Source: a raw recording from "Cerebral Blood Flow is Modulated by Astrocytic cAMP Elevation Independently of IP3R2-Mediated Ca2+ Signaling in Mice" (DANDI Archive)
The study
The authors ask whether raising cAMP in mouse cortical astrocytes changes vessel diameter, and whether calcium release through IP3R2 is needed. Astrocytes of test mice express bPAC, an enzyme that makes cAMP under blue light; control mice, IP3R2 knockouts, startle and whisker stimulation are comparisons.

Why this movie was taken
It is one of many recordings, from the control group for the bPAC mice, given the same kind of light pulse. Awake male, 12 weeks, somatosensory cortex seen from above by one-photon macroscope. The file metadata name an Itpr2 mutant line; exact genotype and what the control expresses are unsure. Albumin-mScarlet labels plasma, so surface vessels are bright. Left: fluorescence. Right: smoothed change from the first 14 s, -5% (black) to +5% (white), mid-grey none. Bright lines along both walls mean widening, dark lines narrowing; one bright and one dark wall is movement. Clip 0 to 89.4 s, 150 frames, about 0.6 s apart, each averaging three raw frames. Blue light 14.2 to 15.2 s; dimming of all vessels then is light leak. Small sideways shifts were corrected and broad brightness changes divided out; slow, even brightening of all vessels can come from background bleaching. Scale not recorded; no depth information.

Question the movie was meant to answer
Does the diameter of surface vessels change after a blue-light pulse in a control mouse, and if so which vessels, when and in which direction?

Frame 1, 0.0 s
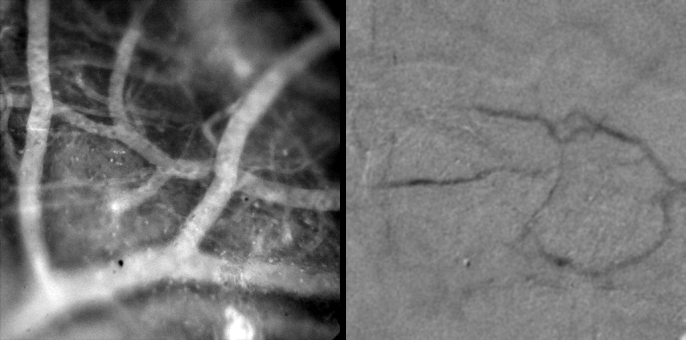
This is the pial circulation on the somatosensory cortex of an awake mouse, with albumin-mScarlet marking the plasma inside the vessels. The wide trunks that join a still larger vessel are probably veins draining the surface; the slender, sinuous branches crossing and passing near them are likelier arterioles, though flow direction is not visible yet. In cortex generally, arteriolar smooth muscle sets diameter and so blood supply, responding to neurons, astrocyte endfeet and arousal, while veins change calibre less and more slowly. In bPAC mice, blue light raises astrocytic cAMP. This control tests whether light itself, or ongoing vascular activity, moves vessel walls without that enzyme.

No light has been given yet, but the vessels are not in a steady state. A connected set of thin branches holds less plasma signal than its mean over the first 14 s, as continuous dark lines that cross the trunk region and curve round a patch of cortex. The deficit fills each lumen rather than lining its walls, so these branches more likely carry blood richer in red cells, which exclude the label, than have narrowed; one frame cannot settle it. The wide trunks show no clear paired wall lines and are within about 1% of their baseline diameter. Resting fluctuation must therefore be separated from any response to light.

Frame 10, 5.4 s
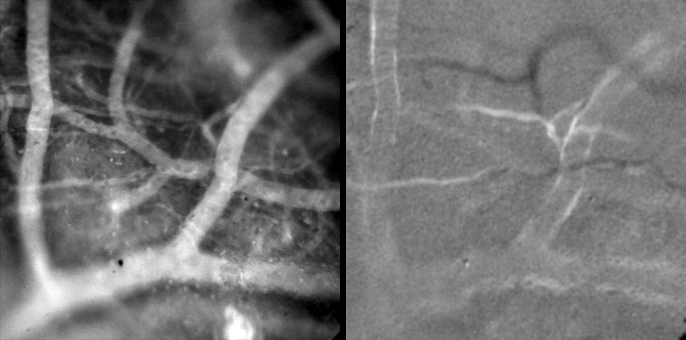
The thin branches are carrying alternating stretches of plasma-rich and plasma-poor blood. In the upper crossing branch the half nearer the edge trunk is bright at 0.6 s; by 1.2 s the bright signal lies at its far end, in the onward branch beyond the central trunk and round the cortical patch; by 1.8 s the crossing branch is dark again. The same order returns at 3.0 to 3.6 s, and at 5.4 s the branch is bright once more. A pressure pulse would stretch a whole branch almost at once, and arteriolar smooth muscle usually needs seconds, so neither explains a signal that occupies part of a lumen and then moves on. Fluctuating haematocrit is the likelier cause. Another curved branch is dark now while its neighbours are bright.

The wide trunks behave differently. Their walls are faintly dark until about 3.6 s, with the central trunk's lower segment about 3% narrow at 3.0 s; then by 4.8 to 5.4 s bright lines line both sides of the central trunk and of the trunk at the edge, which are both about 3% wide by 5.4 s. These probable veins may be filling passively as venous pressure rises, perhaps because the awake mouse moved or strained. No light has been given, so this is spontaneous.

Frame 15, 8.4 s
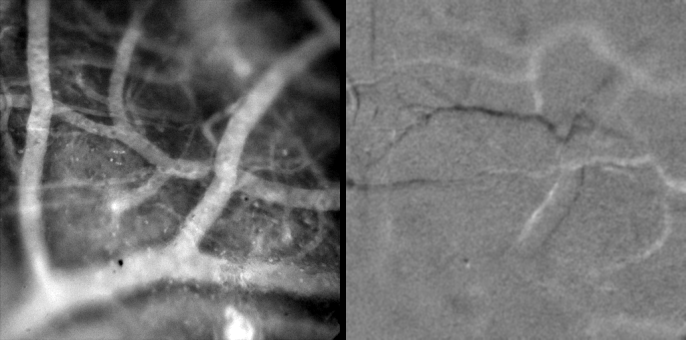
The thin branches are carrying travelling packets of blood with different plasma content, not changing calibre. In the branch running from beside the edge trunk toward the central trunk, a bright stretch sits near the edge trunk at 7.2 s, fills more of the branch by 7.8 s, then appears beyond the central trunk and along the curved branch there at 8.4 s, with darkness behind it. The sinuous branch above fills in the same order. A pressure pulse would cross the network almost at once, whereas here neighbouring branches are in opposite phase: the sinuous branch is bright while the upper crossing branch is dark. Red cells exclude the plasma label, so fluctuating haematocrit is the likely cause; uneven tracer mixing is less likely if this label is secreted continuously by the liver, as albumin-fusion plasma markers can be (PMC9606131). The direction, away from the edge trunk and outward into branches that cross the veins without joining them, fits arterioles.

The edge trunk's paired bright walls fade by 8.4 s, so that slight widening was transient. The central trunk now has one bright and one dark wall and is within 1% of its baseline width, meaning sideways movement. No light has been given.

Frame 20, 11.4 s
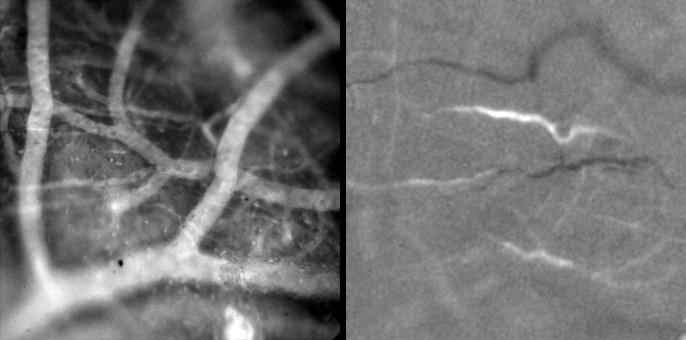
The thin branches are repeating one sequence, so something roughly rhythmic is driving their plasma content upstream. The lower crossing branch is bright near the edge trunk at 9.0 s, bright farther along at 9.6 s and dark at 10.2 s; the same order returns at 10.8 s and 11.4 s. The upper crossing branch peaks at 7.8, 9.6 and 11.4 s, about 1.8 s apart, and the stretch near the central trunk's confluence also repeats.

The signal still behaves as carried blood. It lies only in the first part of a branch in one frame and farther along in the next, and it needs about half a second to travel the lower crossing branch. In rodents breathing runs at about 1 to 2 Hz and the heart at 5 to 10 Hz (PMC12361817), faster than these changes, and averaging within each frame should blunt both. A genuinely slow fluctuation in red-cell content is therefore more likely than an undersampled heartbeat, although a few cycles cannot prove it. What sets the rhythm is not visible.

The central trunk's opposed wall lines fade, so its sideways shift was temporary. By 10.8 s its lower segment is about 2% wide and the edge trunk about 1%, again briefly. This is still before light, and no sustained diameter change is clear.

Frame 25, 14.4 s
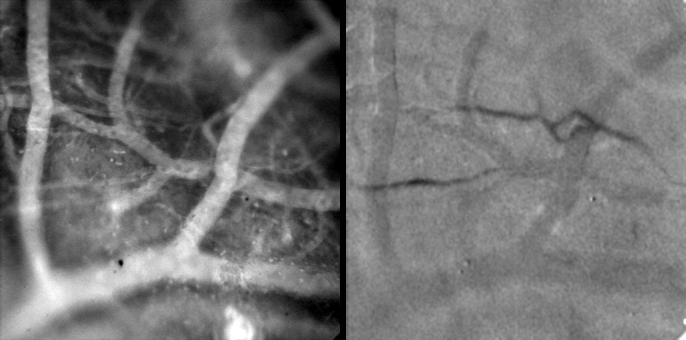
The light has just come on, and no vessel has yet responded. The trunks dim across their whole lumen rather than along paired wall lines, as light leak would produce, their widths stay within 1% of baseline, and arteriolar muscle would probably need longer than 0.2 s to change calibre visibly. The thin branches do turn dark at 14.4 s, but they are on schedule: the same two branches were dark at 12.6 s, the upper one was bright between, at 13.2 s, and the curved branch beyond the central trunk brightened at 12.0 s and again, more weakly, at 13.8 s. Each time, brightness reaches that onward branch one frame after the crossing branch. The roughly 1.8 s alternation of plasma-rich and plasma-poor blood therefore runs into the pulse, which marks it as ongoing and not caused by light.

Just before light, the central trunk has faint dark lines on both walls at 12.6 to 13.2 s, and the edge trunk also has dark wall lines. These probable veins narrowed by about 1%, the reverse of their earlier widening. The central trunk's pairing breaks up by 13.8 s, so this looks like passive baseline fluctuation, against which any later light effect must be judged.

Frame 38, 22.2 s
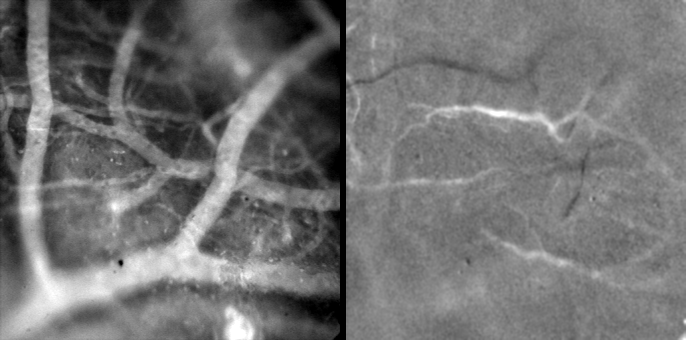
The veins widen briefly as the light ends, with no sustained diameter response by 22.2 s. At 15.6 s the central trunk has bright lines on both walls below its crossing and is about 3% wide; the edge trunk reaches nearly 2% by 16.2 s. By 16.8 s the central trunk has one bright and one dark wall and is at or just below its baseline width, so it is shifting sideways; its dark wall persists to 22.2 s. The edge trunk has faint paired dark walls at 18.0 to 21.0 s, about 1% narrow. The widening is no larger than the spontaneous one before light, and a small movement or startle could explain it, but its timing means a brief effect of the light is not excluded.

The thin branches no longer follow the steady 1.8 s cycle. After its pass at 13.2 s the upper crossing branch has no strong plasma-rich pass until 18.6 s, is dark again through 21.0 s, and is bright at 22.2 s, while the longer sinuous branch above it is bright at 19.8 to 20.4 s and dark at 22.2 s. The order within each pass is unchanged, with the onward branch brightening 0.6 s after the crossing branch at 19.2 s. The supply of plasma-rich blood from upstream has become irregular while its route and transit stay the same.

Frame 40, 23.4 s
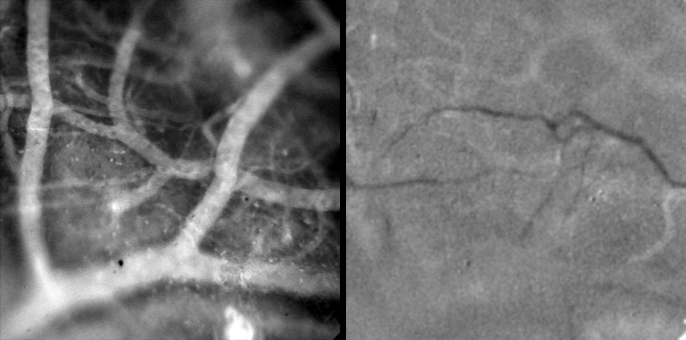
The thin branches are still passing alternating plasma-rich and plasma-poor stretches, not visibly dilating or constricting. The upper crossing branch is bright up to the central trunk at 22.2 s. By 22.8 s that stretch is dark and the bright signal lies beyond the trunk. By 23.4 s the dark stretch has followed along the same path, leaving brightness only in the curved branch farther on. The lower crossing branch changes in a similar order. This bright-then-dark succession along connected vessels again fits haematocrit packets carried outward, as in arterioles, better than a pressure pulse reaching all branches almost together. Brightness swells in the middle of the lumen rather than along its walls, and reversal within 0.6 s is probably too fast for arteriolar muscle.

The central trunk, with only one dark wall before, has faint dark lines on both walls below its crossing at 23.4 s. This probable vein is about 1% narrow, but one frame, resembling the dip before light, does not show a response about 8 s after the pulse.

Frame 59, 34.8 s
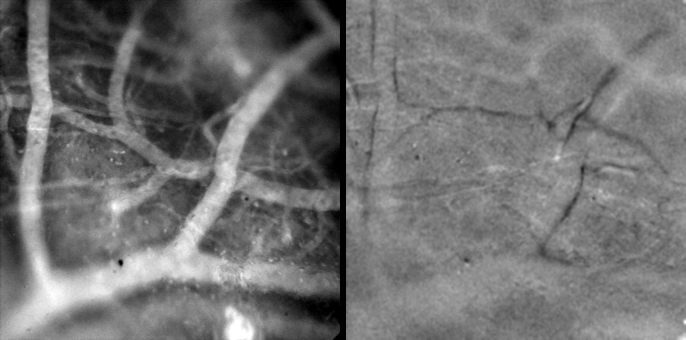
The veins are fluctuating in calibre and position, with no lasting response 20 s after the pulse. At 25.2 s the central trunk has dark lines on both walls below its crossing and is about 2.5% narrow, and the upper edge trunk, with a faint dark pair, nearly 2%, so the slight narrowing suspected at 23.4 s was real. By 31.2 s the central trunk instead has a bright wall opposite a dark one, and by 33.0 s these lines have almost faded. At 34.8 s its upper segment is dark on one wall and faintly bright on the other, while its lower segment is dark on the opposite wall: the two segments are displaced in opposite directions, as if the brain surface is deforming while the awake mouse moves, and the lower one is again about 2.5% narrow. The edge trunk's paired dark walls return, again slight. All this lies within the range seen before light.

Plasma-rich passes through the thin branches continue at uneven intervals. The upper crossing branch is bright at 24.6, 28.2 and 33.0 s and mostly dark between, with the onward branch bright 0.6 s later at 28.8 and 33.6 s. At 28.8 s the sinuous branch, the lower crossing branch and the loop round the cortical patch are bright together. No branch stays bright, so no lasting dilation is evident.

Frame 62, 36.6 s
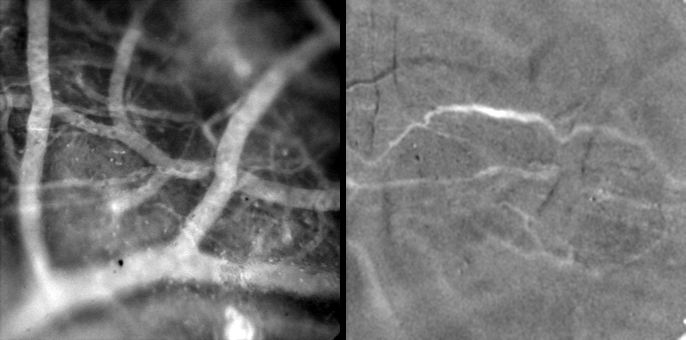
The upper crossing branch has probably received a strongly plasma-rich stretch of blood rather than suddenly dilated. It is dark until 35.4 s, near baseline at 36.0 s and intensely bright at 36.6 s, when it also stands out in the fluorescence itself. A rise of at least about 5% within 0.6 s is probably too fast for arteriolar muscle, so fewer red cells displacing plasma is likelier, though the lumen is too narrow to exclude some widening.

The longer sinuous branch above is out of phase: its bright stretch extends to the central trunk crossing by 36.0 s, then the branch darkens as the crossing branch fills. These two may feed the same onward branch, as connected pial arterioles do in rodents.

The central trunk's opposed wall lines weaken by 36.0 s, so the surface has mostly shifted back. Faint dark lines on both walls at 36.6 s suggest at most slight narrowing, within baseline fluctuation and about 21 s after the pulse.

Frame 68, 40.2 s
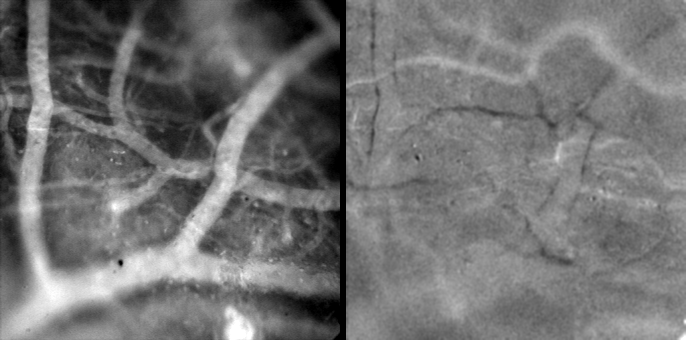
The bright surge has moved on along the arterioles, and the plasma-rich passes continue. By 37.2 s the brightness lies beyond the central trunk, and by 37.8 s the upper crossing branch is dark while the sinuous branch above is bright. The 37.8 s pattern returns almost exactly at 40.2 s, after a weaker pass at 39.0 to 39.6 s. The sinuous branch is usually bright when the upper crossing branch is dark and the reverse, with no delay between them, so the two seem to share a variable supply of red cells: when one receives plasma-rich blood the other receives less plasma. Uneven partition of red cells at an upstream junction outside the field would produce that. In cortical networks red cells and plasma do divide unequally at branch points, most strongly in parent vessels under 10 µm (PMC6750893), so this is a guess for vessels of pial size.

At 37.2 s a short connector visibly links the two crossing branches to one onward branch, supporting the suggested anastomosis; they are probably arterioles.

The edge trunk's upper segment keeps dark lines on both walls from 37.8 s, and the central trunk has them below its crossing, though 39.6 s adds a sideways shift. These probable veins are up to about 3% narrow at 39.6 s, about 25 s after the pulse, but similar narrowing preceded the light.

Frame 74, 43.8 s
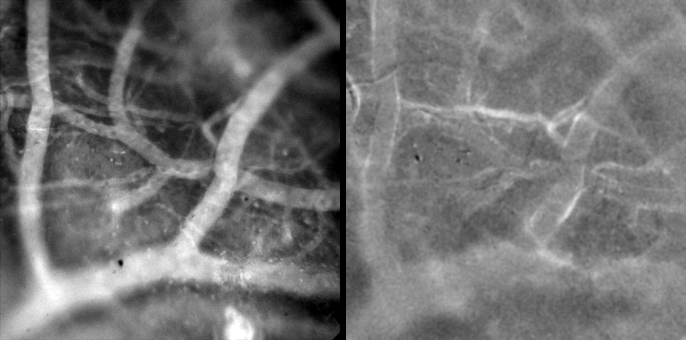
The veins have abruptly widened about 29 s after the light. The edge trunk's paired dark walls fade by 42.6 s, while the lower central trunk shows a dark wall opposite a bright one through 43.2 s, meaning sideways displacement. At 43.8 s both trunks and some tributaries gain bright lines on both walls, strongest along the central trunk, whose lower segment is about 4% wide; the edge trunk and upper central trunk are nearly 2% wide. Such a sudden, shared change suggests passive filling as venous pressure rises, probably because the awake mouse moved or strained. Fine detail across the cortex keeps its sharpness, so a large focus shift is unlikely, though a slight one is not excluded, and one frame does not establish a lasting dilation.

The arterioles carry bounded plasma-rich stretches. One at 42.6 s, in the connector leaving the sinuous branch, lies farther along and across the central trunk at 43.2 s, and the lower crossing branch's brightness also advances outward from 42.0 to 42.6 s. These passes are weaker than those before, and at 43.8 s the upper crossing branch brightens strongly again.

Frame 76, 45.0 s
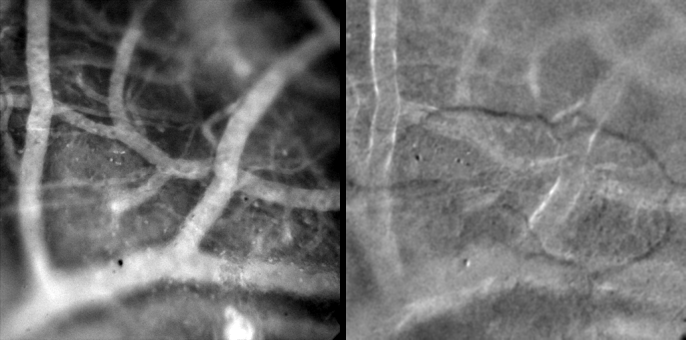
The probable veins stay widened for at least 1.2 s, so the change at 43.8 s was more than a single-frame flicker. At 44.4 s the central trunk has bright lines on both walls below its crossing and is about 6% wide; the edge trunk's upper segment gains a clear bright pair that strengthens at 45.0 s, when it is about 5% wide. The upper central trunk and lower edge trunk widen together with them by 2 to 3%. The central trunk's brighter wall switches sides after 43.8 s and its opposite wall fades by 45.0 s, so sideways movement is superimposed. Passive filling during a body movement or strain remains likely; image detail does not blur, which argues against focus. Onset nearly 29 s after light, and the similar but smaller widening before it, argue against a direct light effect.

The thin branches meanwhile darken in sequence: the upper crossing branch is bright at 43.8 s and dark at 44.4 s, while brightness occupies the onward branch, which is dark by 45.0 s. Plasma-poor blood following plasma-rich blood outward fits better than constriction.

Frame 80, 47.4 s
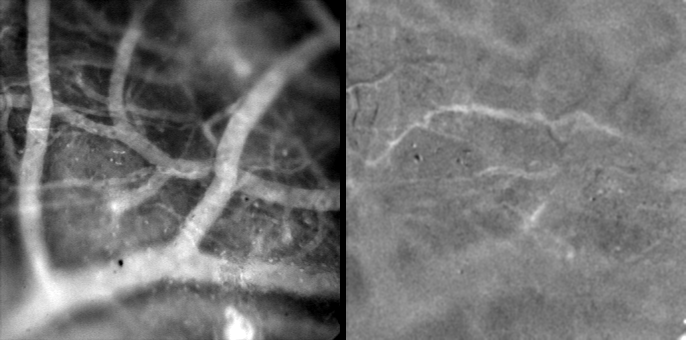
The edge trunk has returned to baseline calibre, so its widening lasted only about 3 s; the central trunk is slower. At 45.6 s both trunks still have bright lines on both walls; these weaken through 46.8 s, and by 47.4 s the edge trunk is within 0.5% of baseline while the lower central trunk, with a short bright line on one wall, is still about 1.5% wide. The shared rise and fall fits passive filling during a brief movement or strain, rather than a lasting response 30 s after light.

The arterioles wait longer for the next plasma-rich pass. The upper crossing branch stays dark from 44.4 to 46.8 s, then brightens along most of its length by 47.4 s. While it is dark, brightness in the sinuous branch reaches its bend at 45.6 s and the lower end of the descending connector by 46.8 s, then mostly vanishes. The main branches still exchange their contents within a frame or so, whereas this short connector takes about 1 s to fill. That fits slow flow through a cross-link with little pressure difference between its ends, though this is a guess.

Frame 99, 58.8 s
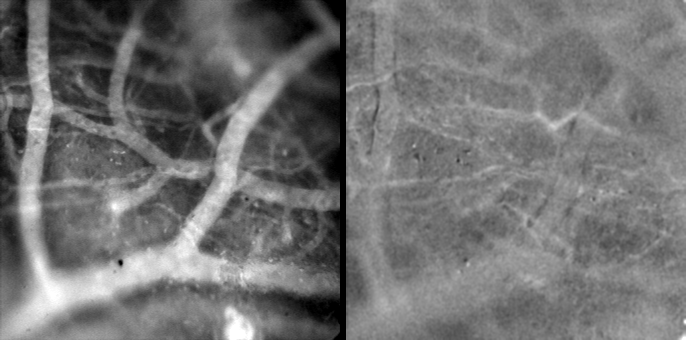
The arterioles keep receiving plasma-rich blood in discrete passes, now at intervals of about 2.4 to 4 s. The upper crossing branch is bright along its length at 47.4 to 48.0 s and again at 50.4, 52.8 and 56.4 s. It is dark while the sinuous branch is bright at 49.2 and 55.2 s. At 51.0 and 57.0 s both crossing branches and their onward branch brighten together, extending into the loop around the cortical patch, 0.6 s after the upper branch first fills. The spacing varies but the order does not, as expected if irregular packets enter upstream and are carried along fixed paths. Brightening fills the lumen without edging it, so no lasting dilation is evident.

The probable veins finish recovering and then narrow slightly. The lower central trunk stays 1.5 to 2.5% wide until about 50 s, longer than the edge trunk. At 55.2 s the edge trunk's upper segment and the central trunk have dark lines on both walls and are about 2% narrow, and the central trunk's lower segment has a faint dark pair again at 58.8 s. Uneven lines suggest some sideways movement. Similar narrowing preceded the pulse, so at 40 to 44 s after it this looks like continuing fluctuation.

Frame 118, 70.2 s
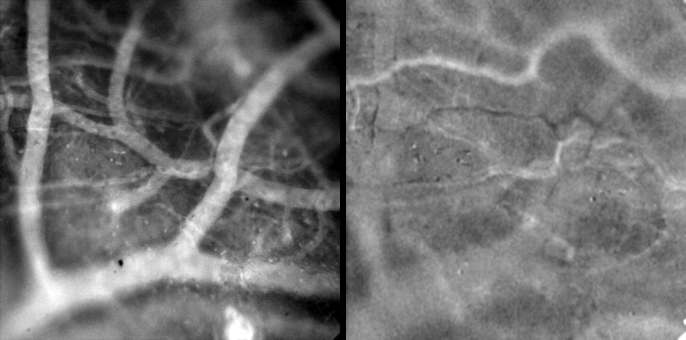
The arterioles are changing what blood they carry, and perhaps by which route, not their calibre. Plasma-rich signal from the sinuous branch alternates between a short connector toward the upper crossing branch, bright at 60.6 to 62.4 s and again at 64.8 and 66.6 s, and the arch above, bright at 63.0 to 64.2 s, 67.8 s and most strongly at 70.2 s. At 70.2 s the upper crossing branch is dark, while bright signal from the lower one climbs a second connector along the central trunk. Shifting pressure balance in this anastomosis could redirect blood, though uneven red-cell content arriving from the joined branches could look similar. The sinuous branch keeps its width as it brightens, so dilation is not the cause.

The central trunk bends at 62.4 s: its upper and lower segments show opposite wall pairings, meaning displacement in opposite directions, as at 34.8 s, and the veins are then about 2 to 3% narrow. At 66.0 s every trunk segment is about 2% wide for a single frame, with bright lines on both walls of the edge trunk, and the bend is gone. By 67.8 s the trunks are near or slightly below baseline. Movement of the brain with brief passive filling fits, and no sustained venous response is evident 55 s after the pulse.

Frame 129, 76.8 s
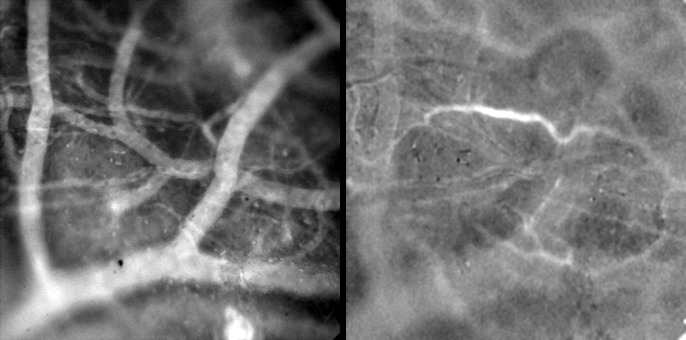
The arteriolar network is still carrying plasma-rich and plasma-poor blood in turn, now about a minute after the pulse. Signal fills the sinuous branch and its arch at 70.2 s, shifts into the connector toward the upper crossing branch at 71.4 to 72.6 s, then appears beyond the central trunk at 73.2 s. By 74.4 s the arch is bright again, with the crossing branch dark, almost as at 70.2 s. At 76.8 s the crossing branch fills intensely, repeating the 36.6 s state, as the sinuous branch fades. In other microvessels, red cells divide unevenly at junctions (PMC6750893), so small pressure shifts upstream could send plasma-rich blood to one branch and red-cell-rich blood to its neighbour. The sinuous branch shows no measurable widening; the upper crossing branch is too narrow to judge.

The trunks widen by about 1 to 2% around 72 s and lose it by 73.2 s. The central trunk's lower segment has a dark wall opposite a bright one at 72.6 to 73.2 s, and that dark wall is bright by 76.8 s, when the segment is about 2% wide. The trunk is therefore moving sideways and back, with no sustained venous diameter change evident.

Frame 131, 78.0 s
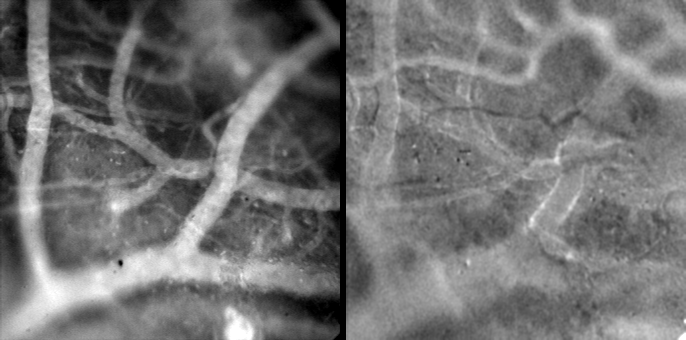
The central trunk, probably a vein, is widening about a minute after the pulse. One wall below its crossing is bright at 76.8 s, both are bright by 77.4 s, when this segment is nearly 5% wide, and the pair is clearer at 78.0 s. Bright lines also outline the edge trunk and parts of a joining tributary, but the edge trunk is only 1 to 2% wide and the upper central trunk is near baseline, so this is more local than the shared widening at 43.8 s. Passive filling as the awake mouse moves or strains remains the likeliest cause, with local deformation or tilt of the surface adding to it. The long delay and the earlier spontaneous episodes argue against a direct light effect.

In the arterioles the plasma-rich packet moves on. The upper crossing branch goes from intensely bright to mostly dark within 0.6 s, too fast for muscle to be likely. At 77.4 s the lower crossing branch, its connector and the onward branch carry the plasma-rich signal; by 78.0 s it lingers mainly around the connector, while the sinuous branch and arch fill. This fits packets of differing haematocrit reaching shared paths with different delays.

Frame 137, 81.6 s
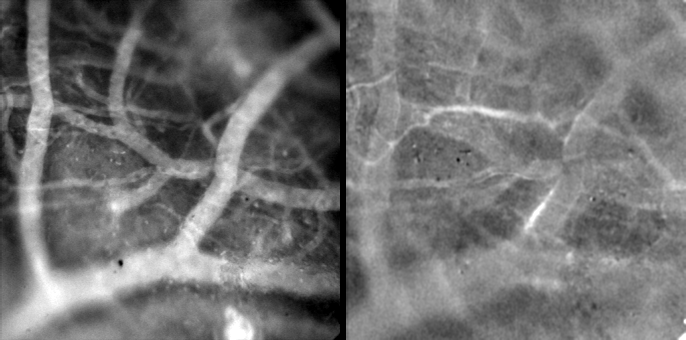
The arterioles are stepping through one repeating sequence. The upper crossing branch is bright at 79.2 s. The lower crossing branch, its connector and the onward branch are bright at 79.8 s, the sinuous branch and arch at 80.4 s, and the connector from the sinuous branch at 81.0 s. At 81.6 s the crossing branch fills again. With the 76.8 s surge, this makes three passes about 2.4 s apart, a spacing seen in some earlier passes but not all. Heartbeat and breathing are faster in rodents and vasomotion usually slower, at 0.05 to 0.25 Hz (PMC12361817), so this rhythm of about 0.4 Hz belongs clearly to none of them; a slow oscillation in how red cells are shared out upstream is the best guess.

The lower central trunk stays wide. Apart from a dip to about 2% at 78.6 s, it remains 3 to 5% wide through 81.6 s, so this episode has lasted over 4 s. Nearly all of it comes from one wall, bright and displaced outward, while the opposite wall stays close to its baseline position. The upper central trunk does not widen, and the edge trunk widens by at most 2%. Local bulging or tilt of the surface explains that better than a rise in pressure shared by all the veins, over a minute after the pulse.

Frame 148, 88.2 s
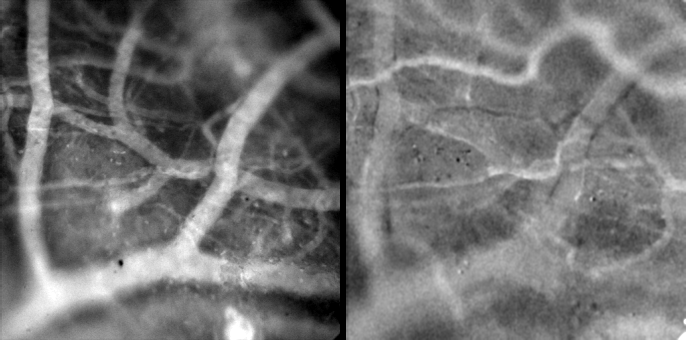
The arterioles keep their repeating sequence for another turn, then miss one, with no lasting calibre change. The upper crossing branch is plasma-rich again at 84.0 s, 2.4 s after 81.6 s, and the sinuous branch and arch match at 82.8 and 85.2 s. At 86.4 s, when the next pass would be due, the crossing branch stays dark and plasma-rich signal instead occupies the connector from the sinuous branch, from 85.8 to 87.6 s. By 88.2 s that connector is empty of the bright signal, which fills the arch strongly. A rhythm fixed by the heart or breathing would not be expected to skip, so an irregular supply of plasma-rich blood from upstream fits better; a slow oscillation that drifts is not excluded.

The lower central trunk's widening ends: it is about 3% wide at 82.8 s and within 1% of baseline by 84.6 s, as its bright wall fades. By 88.2 s the central and edge trunks both have a dark line on the wall facing the same way, and the edge trunk's opposite wall is brighter, so the surface is probably shifting sideways. No sustained venous widening or narrowing is evident 73 s after the pulse.

